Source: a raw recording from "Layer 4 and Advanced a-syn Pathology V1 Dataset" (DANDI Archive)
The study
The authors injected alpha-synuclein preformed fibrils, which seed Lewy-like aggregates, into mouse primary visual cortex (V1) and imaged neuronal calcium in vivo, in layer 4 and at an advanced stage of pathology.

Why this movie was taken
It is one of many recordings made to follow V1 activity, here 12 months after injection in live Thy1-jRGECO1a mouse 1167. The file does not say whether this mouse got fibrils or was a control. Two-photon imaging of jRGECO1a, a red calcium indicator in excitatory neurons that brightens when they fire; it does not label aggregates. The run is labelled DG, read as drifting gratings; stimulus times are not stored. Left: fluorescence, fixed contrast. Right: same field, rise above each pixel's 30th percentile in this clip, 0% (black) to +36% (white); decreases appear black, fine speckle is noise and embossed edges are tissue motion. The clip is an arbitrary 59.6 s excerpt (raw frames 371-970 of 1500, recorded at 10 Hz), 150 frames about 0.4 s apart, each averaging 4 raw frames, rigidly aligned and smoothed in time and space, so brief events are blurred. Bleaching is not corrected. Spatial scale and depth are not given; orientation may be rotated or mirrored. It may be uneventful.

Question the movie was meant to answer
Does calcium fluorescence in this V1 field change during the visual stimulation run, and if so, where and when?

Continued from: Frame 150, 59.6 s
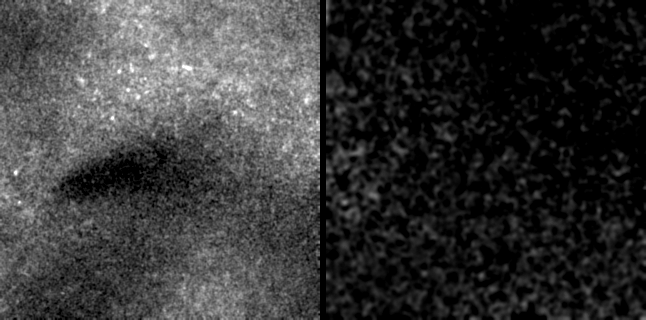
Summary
In mouse V1, spikes let calcium into excitatory neurons and jRGECO1a brightens, then fades within a fraction of a second as pumps clear the calcium. Here the signal came mainly from neuropil, the mesh of dendrites and axons, with few clear somata. The network alternated between diffuse rises and lulls on a cycle close to 4 s. Crests came at about 3.6, 7.4, 11.0, 14.4 (prolonged to 16.4), 19.6, 23.4, 27.2, 35.2, 39.2, 43.0 (weak), 46.8, 51 (a plateau from 50.4 to 52.0), 55.2 and 59.2 s, with a weak, split response near 30 to 32 s and an extra rise at 41.6 s. Many built gradually and ended abruptly, with lulls at 8.4, 17.2, 20.8, 25.2, 34.0, 44.4, 53.2 and 56.4 to 58.4 s. Averaged over cycles, the rise is similar everywhere, about 6% from trough to peak, so the densely labelled side does not generally lead. A few compact elements, probably bits of dendrite, axon or soma, kept their own timing. Pooled firing probably drove most of this; bleaching slowly lowered the dense neuropil by about 15% over the clip.

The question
The movie answers this largely. Fluorescence clearly changes across the whole field, again and again, about every 4 s. Three comparisons favour visual stimulation. Four runs labelled as gratings, from three mice, share a 4 s cycle with nearly the same timing from the start of recording, while spontaneous runs from this mouse and another lack it. The rises in this field scale with local fluorescence, unlike a uniform wash of screen light. The steady bright spots do not brighten with the neuropil, unlike a change in focus, absorption or laser power. In other V1 work neuropil responds to gratings more reliably than nearby somata (PMC5519560). Two cautions remain: stimulus times are not stored, and in this mouse's other grating run the rise is equally large in dark and bright tissue, so some screen light may reach the detector. Some local activity departs from the cycle: the dense neuropil alone stays raised at 15.6 s, and an element beside the shadow is active at 0.4 to 4.4 s and 16.0 to 20.0 s. Rise size may also reflect arousal, and nothing here identifies pathology or treatment.

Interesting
1. The vessel shadow seems to broaden whenever the neuropil dims, but most of this is the dimmer field around it. Relative to its flanks it changes by only a few per cent in most lulls, with clearer widening near 25.2, 44.4 and 53.2 s. These could be vasomotion following activity, or movement in depth. Labelled plasma with depth tracking would separate them.

2. A compact element beside the shadow is active in the first seconds, at 16.4 to 16.8 s, and again by 18.4 s ahead of the network, then falls with it by 20.4 s. It may be a process with its own input or tuning. Confidence is moderate, since focus could reveal it. Faster, higher-magnification imaging with timed gratings would test its tuning.

3. The shape and size of the rise differ between cycles: mainly dense neuropil at 15.6 s, mainly tissue beyond the shadow and one dense flank at 50.8 s, nearly even at 27.2 s, weak near 31 s. Different grating directions, brain state or travelling activity could do this, but confidence is low because focal tilt could mimic it. Motion-controlled imaging with stimulus, pupil and running records, repeated in fibril and control mice, would test it.

